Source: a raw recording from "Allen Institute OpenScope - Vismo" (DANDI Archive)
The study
Awake head-fixed mice on a running wheel watch moving random dots while a multiplane two-photon microscope records V1 and higher visual areas. A circular patch (figure) and a background of dots appear alone or together, to ask how cortical cell types and areas process visual motion and figure-ground interactions.

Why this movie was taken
It is one of many recordings, here from a session part varying dot speed. Pvalb-Cre;Ai162 mouse 731327 expresses GCaMP6s in parvalbumin (PV) inhibitory interneurons; brightening reports calcium rises that follow firing. Left panel: V1, 261 µm deep. Right panel: anterolateral area AL, 159 µm deep, recorded together. Grey scale, fixed contrast set separately per panel, so brightness cannot be compared between them. Pixels 0.936 µm (panel about 375 µm wide). 158 frames, 0 to 49.69 s, about 0.32 s apart, each averaging 3 raw frames, lightly smoothed. Planes were motion-corrected; bleaching was not. No dots until 6.8 s, then 1 s of dots every 1.5 s: patch, background or both, directions 0, 90 or 180°, speed 0.7, 3 or 6 stimulus units, coherence 100%. Mean running speed was 0 cm/s throughout. Slow calcium signals may overlap between closely spaced stimuli.

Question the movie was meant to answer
Does the fluorescence of PV cells in V1 and AL change when dots start, and does it differ between stimuli, cells or areas?

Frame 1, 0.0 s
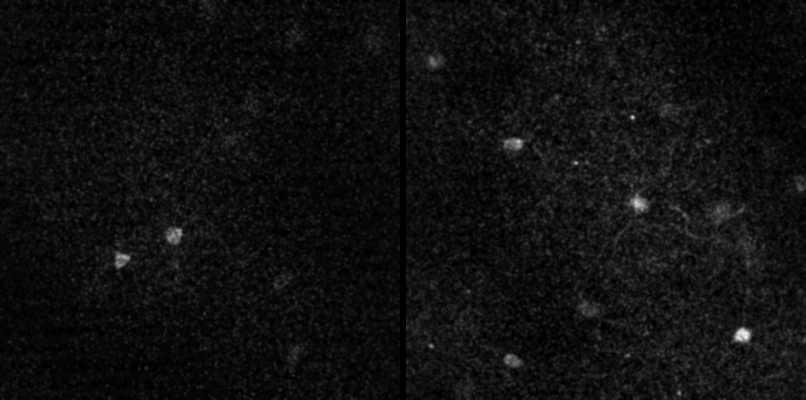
These PV interneurons are mostly fast-spiking inhibitory cells, typically basket cells that wrap the somata of nearby pyramidal neurons. Other work shows that they pool input from many local excitatory cells (and, in V1, also from thalamus), so they tend to be broadly tuned and to rise with local network drive, controlling its gain and timing. V1 sends motion signals on to AL, a higher area that in other studies favours fast-moving stimuli. The experiment asks whether dot onsets recruit PV cells in each area, and whether patch, background, direction or speed matters. GCaMP6s reports their firing slowly, as smoothed calcium rises.

The cortex is now in its pre-stimulus state, with no dots for another 6.8 s and the mouse not running. V1 shows two clear PV somata lying close together, plus a few faint ones that are probably dim or out of focus. AL shows about four distinct somata, several fainter ones, and thin curving neurites near the central cell, probably dendrites or axons of PV cells. This sparseness fits a minority cell class; the unlabelled pyramidal cells between them are invisible. A single frame cannot separate ongoing firing from high indicator expression, so the bright cells simply set the baseline.

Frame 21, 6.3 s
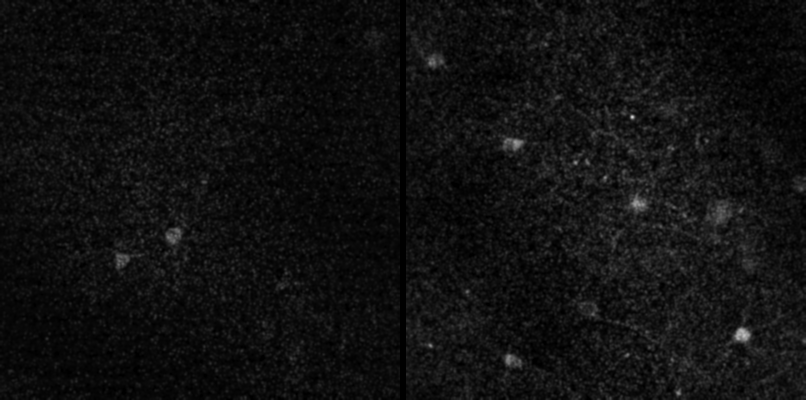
With no dots yet and the mouse still, the PV cells settle to a lower baseline rather than firing in a new burst. Both V1 somata dim over roughly the first 3 s and then stay low. In AL, the central soma and the brightest one also fade modestly, while the other clear somata hold fairly steady. One reading is that calcium left from earlier firing was cleared by pumps and buffers as network drive, and with it PV firing, eased. GCaMP6s decays over about this timescale, but bleaching or a small depth shift could also lower the signal.

A depth shift is plausible: in AL, the curved neurites beside the central cell fade while others come into view, and one dim soma now looks like a ring trailing a thin process, as expected when the section crosses a cell whose nucleus excludes GCaMP. These neurites are therefore probably moving through focus, not switching activity. Dots begin in about 0.5 s, so the lower level is the fairer baseline.

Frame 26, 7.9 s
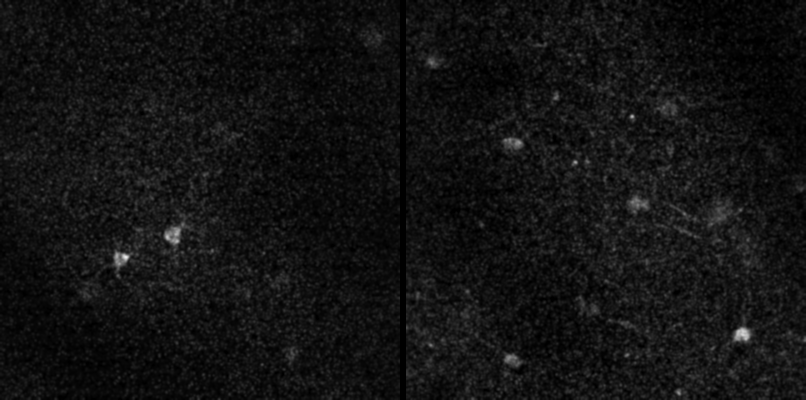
V1's PV cells are probably recruited by the first dots, a lone patch at the slowest speed. Both bright somata are still dim at 6.6 s, edge up at 7.0 s, clear their resting fluctuations by 7.3 s and reach roughly two to two and a half times their pre-dot level by 7.9 s, just after the dots should have ended. The likely route is retina to thalamus to V1, with thalamic axons and nearby pyramidal cells exciting PV cells together. Spikes then open voltage-gated calcium channels, and slow GCaMP6s turns the burst into a ramp lasting about a second. Fainter V1 somata and the neuropil around the pair brighten over the same second, and short processes, probably proximal dendrites, show beside both cells, as expected if much of the local PV network is drawn in.

AL shows no matching joint response: its brightest soma gains about a quarter, the central one weakens and the upper and lower clear somata hold. Brain movement should disturb both areas, and neither plane slips noticeably here, so firing explains V1's rise better than refocusing, though small depth changes cannot be excluded. One onset cannot establish an area difference or a stimulus preference; repeats must show whether V1's rise follows the dots.

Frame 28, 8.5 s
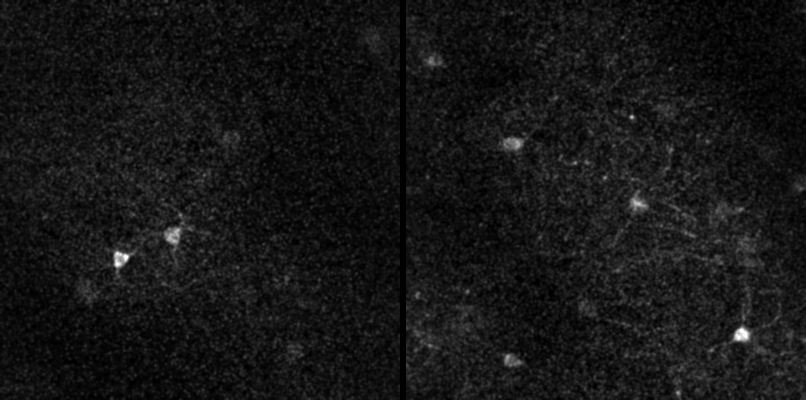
PV cells in AL now join the response, early in the second presentation (from about 8.3 s), a full background at the fastest speed. Between 8.2 and 8.5 s the brightest AL soma gains about a fifth as its thin processes, probably dendrites, become visible; the upper clear soma gains as much, and the central one stands about 60% above its level at 7.9 s. The lower one only begins to edge up. In V1 both neighbours still climb, but unequally: the one farther from the middle of the plane has gained about 70% since 7.9 s, the other about a tenth.

If this is firing, local pyramidal input, including activity relayed from V1, probably drives the AL cells, and spikes backpropagating into dendrites would open calcium channels there as well. The change of stimulus may matter as much as the extra time: earlier work found AL cells tuned to faster motion than cells of another higher area, PM [PMC3779894]. Calcium left from the first dots may add to the rise. Focus still matters: the central cell turns from a rounded to a star-like outline and the diffuse soma beside it fades. But several somata gaining together while the planes barely slip favours recruitment over a depth shift alone.

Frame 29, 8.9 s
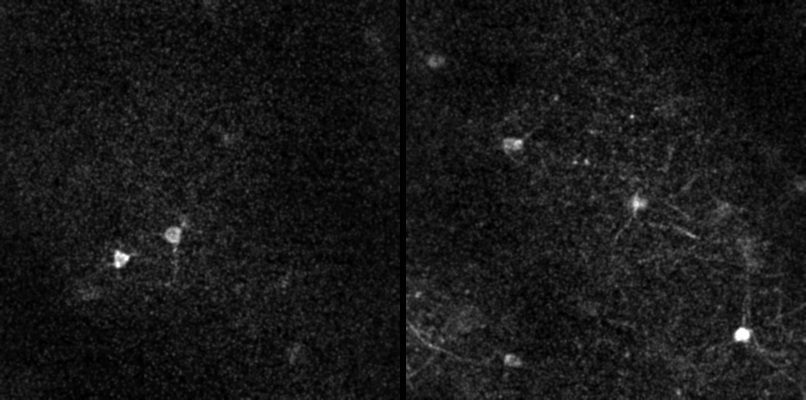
PV cells in both areas keep climbing midway through the second dot presentation. In AL the brightest soma gains about a quarter on 8.5 s and now looks evenly filled, with more of its branching processes visible. The central soma gains about a third and the upper clear one about a fifth, while the lower one is now some 30% above its level at 8.2 s. In V1 the neighbour farther from the middle of the plane reaches about five times its pre-dot level and the other about two and a half times. A full field of fast dots probably excites many pyramidal cells at once; PV cells pool that drive, and slow GCaMP6s adds each new burst to calcium not yet cleared.

A long, thin neurite also appears near the lower clear soma, with no obvious parent cell in the plane. It could be a dendrite or axon of an active PV cell outside the plane. Some refocusing is possible, because V1's neighbour nearer the middle becomes a ring with a descending process, probably a new section around its nucleus. Movement alone, however, would not brighten every clear soma in two areas.

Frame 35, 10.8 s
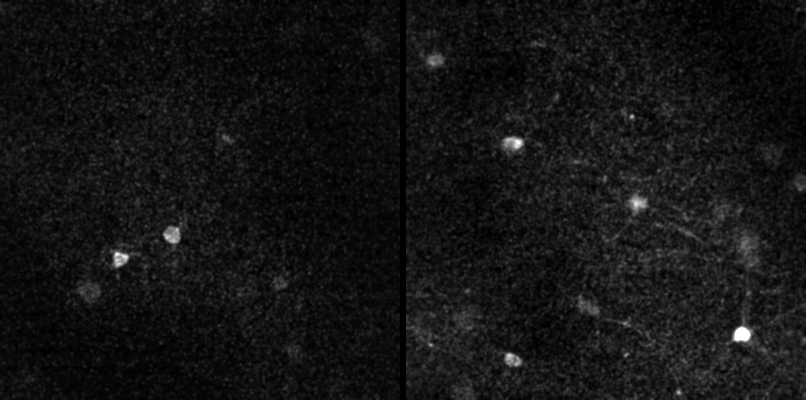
AL's sampled PV cells are recruited as a group, outlasting the background dots that ended near 9.3 s. The brightest soma passes the display ceiling from about 9.2 s, which could hide further rises, and is still high at 10.8 s. The central soma peaks at 9.5 s at more than twice its resting level. The upper and lower clear somata reach about 2.6 and 2.3 times theirs by 10.1 s, so even the lower cell is strongly active. This broad recruitment fits cells pooling shared excitatory drive, with calcium from successive bursts summing faster than it is cleared.

The third presentation (about 9.8 to 10.8 s), a slow patch alone, adds no obvious new step: by its end the central soma has lost about a quarter of its peak and the upper one is easing, as if clearance is overtaking entry. The central cell's star-like outline and the long neurite near the lower clear soma fade too, while the ring-like soma and its trailing process return, so some refocusing is likely.

In V1 the neighbour farther from the middle of the plane falls by about a quarter from its 9.2 s peak, while the other stays level, changing from a ring to a filled profile. The third onset thus evokes no clear shared V1 response.

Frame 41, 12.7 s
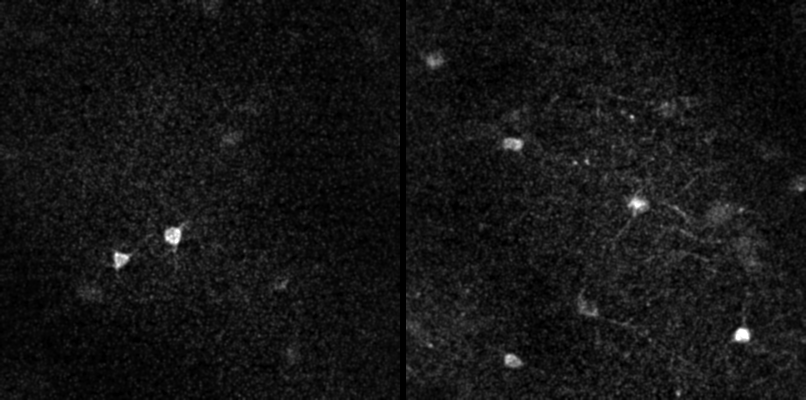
The fourth presentation (about 11.3 to 12.3 s), patch and background together, probably recruits PV cells in both areas, though unequally. In V1, the neighbour nearer the middle of the plane gains about 60% between 11.4 and 12.7 s, starting while the dots are on, and the other under a fifth. In AL, the central soma gains more than half by 12.3 s and the lower clear one about a quarter from its dip at 11.7 s. The upper one dropped before the onset and then holds, while the brightest leaves part of the display ceiling and eases by about a tenth, as if its calcium is starting to clear. PV cells may weight the stimulus differently according to their local excitatory inputs.

Tissue movement remains a rival. AL's central cell regains its star-like outline and descending process, neurites sharpen beside it, and the diffuse elongated soma above the brightest cell fades. The V1 neighbour starts ring-like and fills in, with its descending process clearer from 11.7 s as the soma brightens. A depth shift could do both, but gains in three cells across two areas while the brightest cell eases suggest firing as well.

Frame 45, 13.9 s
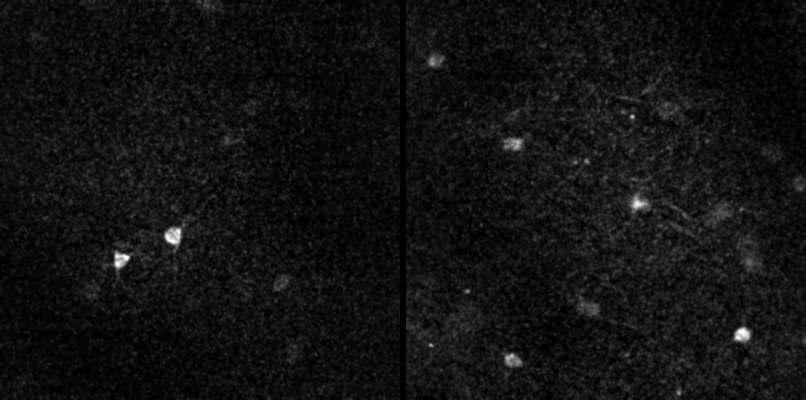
AL's PV cells ease together during the fifth dot presentation (about 12.8 to 13.8 s), with no shared onset rise, although the stimulus is the same slow patch and background as the fourth. The brightest soma falls from the display ceiling, losing nearly a fifth, and by 13.9 s its interior is uneven again. The central soma holds until about 13.3 s, then dims by a fifth; the upper clear soma loses about a quarter and the lower one about 15%, mostly in one step near 13.3 s. Probably these cells are firing less and pumps are clearing calcium faster than new spikes add it. Adaptation of their excitatory inputs to the repeat, or a lapse in general network drive, could both do this.

The central cell's descending process fades while its neighbouring paired neurites persist, so refocusing may contribute, though a joint decline of four well-separated somata is better explained by weaker shared drive.

V1's two neighbours stay bright through the same dots, with only small changes in profile, which also argues against a general loss of signal. Sustained calcium could explain this, but gives no clear fifth response. The areas differ here, without showing stimulus selectivity.

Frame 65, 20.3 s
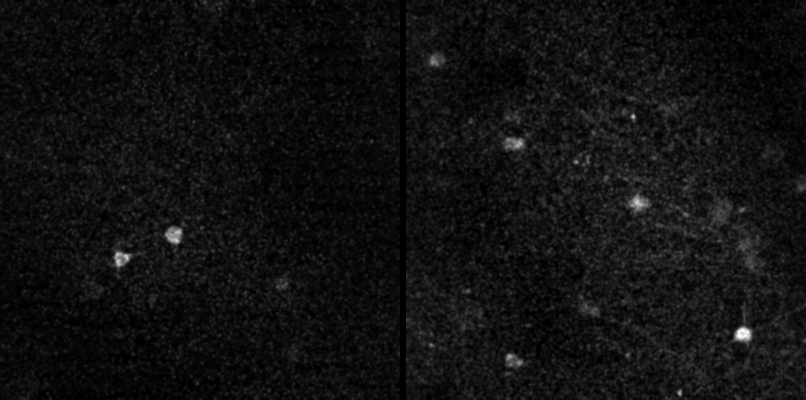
V1's PV cells climb again before they quieten. The neighbour nearer the middle of the plane gains over 40% from 14.2 to 16.8 s, and both brighten in the presentation from 15.8 s. From 18.0 s they fall, losing roughly 40 to 50% by 20.3 s across the presentations at about 17.3 s (patch alone) and 18.8 s (patch and background). A slow, shared decline suggests weakening common excitation, perhaps from adapting thalamic or pyramidal inputs, less effective stimuli or lower arousal, with calcium clearance outpacing entry from new spikes. The cells keep similar outlines at 19.3 s, so refocusing alone is a poor explanation.

AL follows only in part. Its lower clear soma drops to a low plateau by about 15 s, and the central one peaks near 16.8 s. Around the patch-alone presentation the brightest, central and upper somata all sink, the upper one by nearly half, so that patch probably gives AL's cells little drive. When the background returns at 18.8 s, the brightest soma gains about 50% and the upper one about as much by 19.9 s, with an ascending process sharpening, while V1 keeps falling. The cells here therefore differ in what drives them, though changing neurites leave depth as a contributor.

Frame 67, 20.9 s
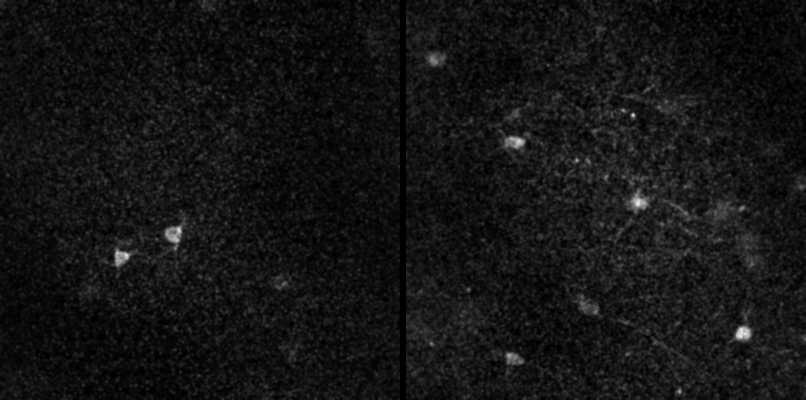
V1's PV cells show no clear recruitment in the first 0.6 s of the tenth presentation (from about 20.3 s); the tissue has most likely moved through focus. Both somata stay close to their lowered level, but the neighbour nearer the middle of the plane changes from a filled profile to a ring around a dark nucleus, with processes above and below by 20.9 s.

In AL, the central soma regains its star-like outline and descending process, its neighbouring neurites sharpen, and the ring-like soma connects to a thin process about 100 µm long, probably a dendrite. The brightest soma instead dims by about a fifth. Both planes also slip sideways by about 1 µm together. Such simultaneous changes in the two areas fit a small brain movement, perhaps from a posture change, better than calcium entering arbors while most somata barely gain. The upper clear soma brightens by about a quarter, so local drive from the background dots remains possible.

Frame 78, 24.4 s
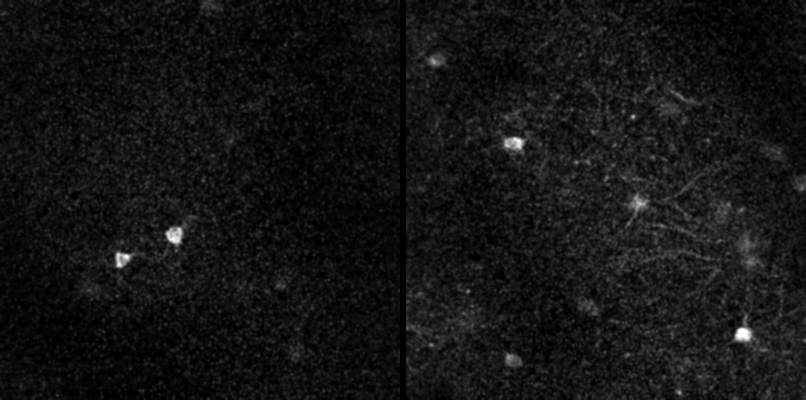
V1's PV pair is probably recruited again, with AL following later. Both V1 somata are at a low near 21.8 to 22.2 s. The neighbour nearer the middle of the plane rises from 22.5 s, within a second of the eleventh onset (about 21.8 s, patch and background), nearly doubles by 23.7 s and is already easing by 24.4 s; the other climbs more slowly, to about 70% above its low. AL's brightest soma begins to rise at 23.1 s, just before the twelfth onset, then climbs through that presentation (about 23.3 to 24.3 s, with a fast background) to the display ceiling, and the upper clear soma nearly doubles from 22.8 s. This V1-then-AL order resembles the first two presentations and could reflect building excitation, but a lag of roughly a second is far too long for synaptic relay alone. Different stimulus preferences are equally possible.

Many curving neurites emerge around AL's central cell, mostly after 23.7 s, yet its soma has dimmed and the ring-like soma's long process has faded. Those neurites therefore probably entered focus, though calcium in active arbors could help reveal them. Both planes slip sideways by about 2 µm around 22.5 to 23.1 s, so V1's early rise may be partly movement, but the gains in both areas continue after they settle.

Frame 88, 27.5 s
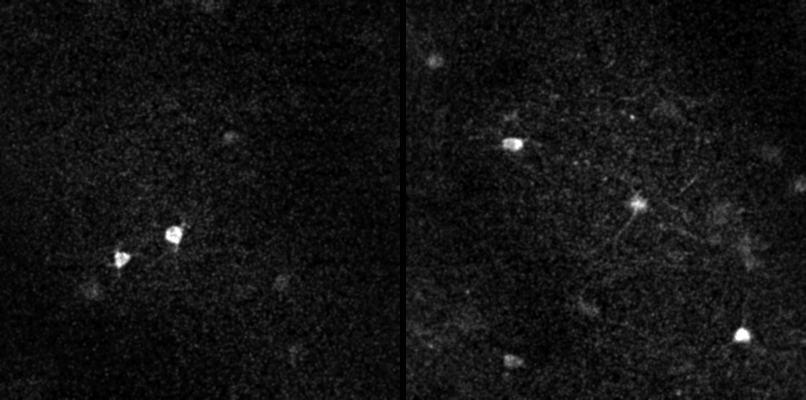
V1's PV pair gets another shared excitatory push, probably from the thirteenth presentation (about 24.8 to 25.8 s), a background alone at the fastest speed. The somata brighten from 25.3 s and by 26.0 s have gained about 40% and 60% on 25.0 s, with short processes, probably proximal dendrites, standing out on both. Thalamic and pyramidal inputs shared by neighbours could produce such a joint rise, with GCaMP6s summing the spikes. The fourteenth presentation (about 26.3 to 27.3 s) adds nothing clear: the neighbour nearer the middle of the plane holds a plateau, as if calcium entry and clearance balance, while the other eases by under a fifth. The outlines change little and neither plane slips noticeably, so firing explains this rise better than the earlier ring-to-filled change.

AL's PV cells take part as well. The brightest and upper clear somata gain about 15% from levels that are already high, and the brightest is partly hidden by the display ceiling. The central soma softens until 25.3 s, then gains some 70% by 27.2 s as its descending process returns, and even the lower one edges up. Most neurites around the central cell fade by 27.5 s, so depth movement probably adds to its change, but the joint timing suggests firing too.

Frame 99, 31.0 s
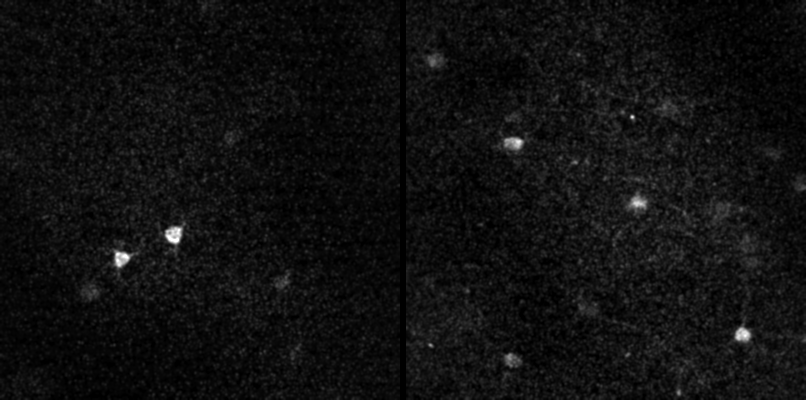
V1's PV pair gets a further shared push, probably from the fifteenth presentation (about 27.8 to 28.8 s, patch and background). The neighbour nearer the middle of the plane is already bright and gains only about a tenth by 28.8 s, until its soma looks evenly filled at 28.8 to 29.8 s, with processes above and below it. The other had eased and recovers about a third between 27.9 and 28.5 s. Shared local excitation fits this better than separate inputs. The sixteenth presentation (about 29.3 to 30.3 s) brings no clear further climb. Both then fall by 15 to 20% between about 30.1 and 31.0 s, and the nearer cell's interior is uneven again, as if calcium clearance has overtaken entry.

AL's PV cells mostly ease instead. The brightest soma leaves the display ceiling by 28.8 s, partly recovers by 30.1 to 30.4 s and drops by about a quarter by 31.0 s. The upper clear soma has lost about 30% since 27.5 s. Weaker drive or adapting inputs are plausible. The central soma holds until 30.4 s, then dims as its neighbouring neurites fade, so depth movement probably contributes. The seventeenth presentation (from about 30.8 s) is too recent to judge.

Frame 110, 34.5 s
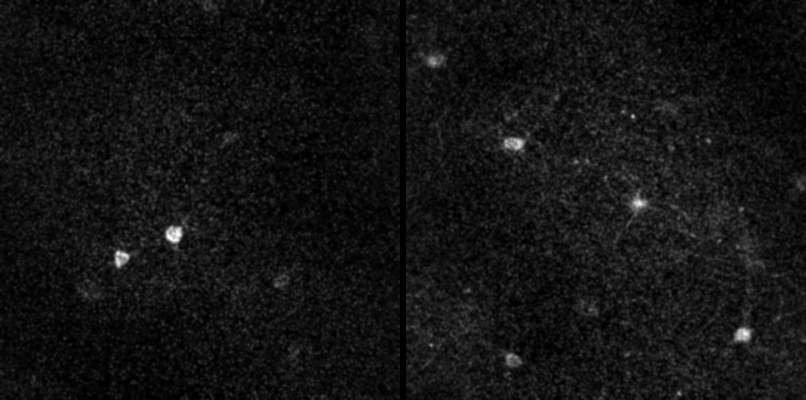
PV cells in both areas lose calcium while patches appear alone, and several AL cells recover once the background returns. Through the seventeenth and eighteenth presentations (about 30.8 to 31.8 s and 32.3 to 33.3 s, both lone patches), V1's neighbour farther from the middle of the plane falls by about a third by 33.2 s. The other dips, brightens by some 30% at 32.3 s, then returns; its neighbour shows only a small bump. In AL the central soma loses about a third and the upper clear one over a quarter by 33.5 s, and the brightest about 15%. Weak drive from a small patch, with clearance outpacing entry, would explain this shared sag.

Early in the nineteenth presentation (from about 33.8 s, patch and background), AL's central and upper somata gain about 40% by 34.5 s from their 33.5 s lows, and the lower one gains as well, while the brightest hardly changes and V1 shows no step. The central cell abruptly regains its star-like outline with descending and curving processes, and both planes slip back sideways by about 1 µm, so refocusing contributes there. Gains in several separate AL somata nevertheless suggest real recruitment.

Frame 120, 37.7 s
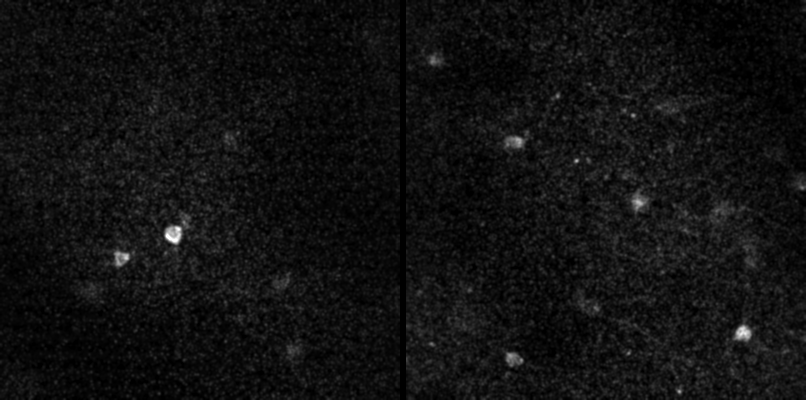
PV firing probably eases in part of both networks over two more presentations, both slow patches alone (about 35.3 to 36.3 s and from 36.8 s). In V1, the neighbour farther from the middle of the plane loses about a quarter, mostly by 36.1 s, and stays low, while the other remains bright. Cells this close share much local input, so the split suggests that each also has its own drive. However, the dimmer soma is more ring-like by 37.7 s and the brighter one is ring-like at 35.4 s, then more filled from 36.7 s, so refocusing contributes.

In AL, the central soma is still gaining at 34.8 s, holds at 35.1 s, then dims quickly from 35.4 s to about 60% of that peak. The upper clear soma fades by over 40% with its outline largely kept, which fits calcium clearance outpacing entry. The brightest soma rises by about a fifth near 36.4 to 37.3 s and then falls back, and the lower one shows little net change, arguing against uniform bleaching. The paired neurites beside the central cell come and go before fading by 37.7 s, probably through focus. Neither onset evokes a shared rise.

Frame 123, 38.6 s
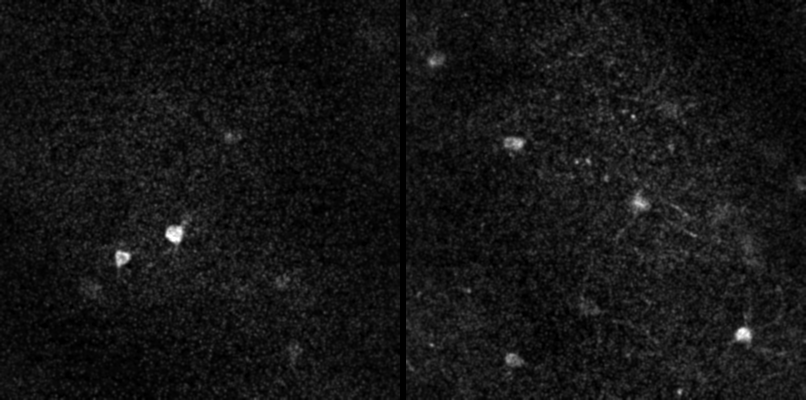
PV cells in both areas gain calcium together, around the onset of the twenty-second presentation (about 38.3 s), a background alone after two lone patches. In V1, the soma nearer the middle of the plane becomes more evenly filled, gaining under a tenth, and its neighbour recovers by nearly half from 37.7 to 38.6 s. In AL, the upper clear soma gains over 40%, the central one about a quarter and the brightest about a fifth; the lower one barely changes. Some of this, especially in the brightest AL soma and the dimmer V1 soma, is already under way by 38.3 s, so the dots cannot have started all of it. But the upper and central AL somata make most of their gain between 38.3 and 38.6 s, and the V1 neighbour about half. Fast recruitment by the returning background, on top of a general lift in cortical excitation, would fit.

Movement probably contributes too. AL's paired neurites sharpen abruptly by 38.6 s and the central cell's descending process is clearer again, and short processes emerge below both V1 somata, so refocusing may inflate the apparent recruitment.

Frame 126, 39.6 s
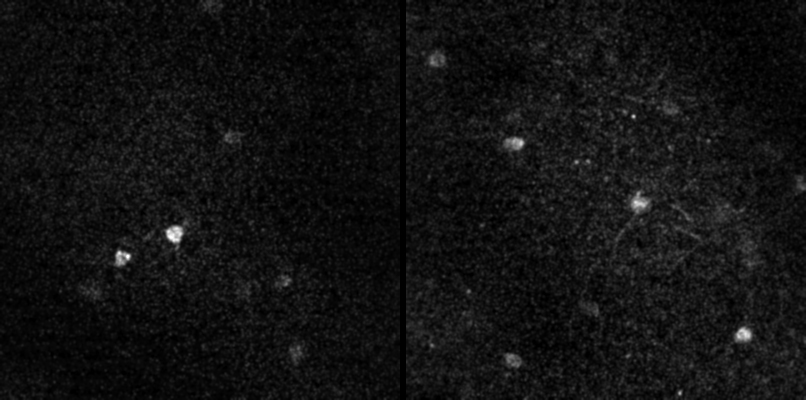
V1's PV pair gains nothing more from the twenty-second presentation (about 38.3 to 39.3 s); the rise seen at 38.6 s has already begun to reverse. The neighbour nearer the middle of the plane loses about 15% by 39.6 s and becomes slightly uneven inside from 39.2 s, and the other loses nearly a fifth, as if calcium clearance were overtaking entry. The second soma's ring-like profile also breaks into patches and its short process fades, so refocusing may add to its loss.

AL's cells diverge. The brightest soma stays filled through 38.9 s, then dims by about a fifth and turns uneven, probably as its firing eases; the lower clear soma falls by a similar share and the upper one only slightly. The central soma becomes star-like and about a quarter brighter by 39.2 s, and its descending process lengthens into a curved arbor by 39.2 to 39.6 s, with more branches around the paired neurites, which themselves peak at 38.9 s and lose half their signal by 39.6 s. Calcium entry could add to the central cell's gain, but neurites coming and going within a second while other somata dim fit movement through focus better than a shared response to the dots.

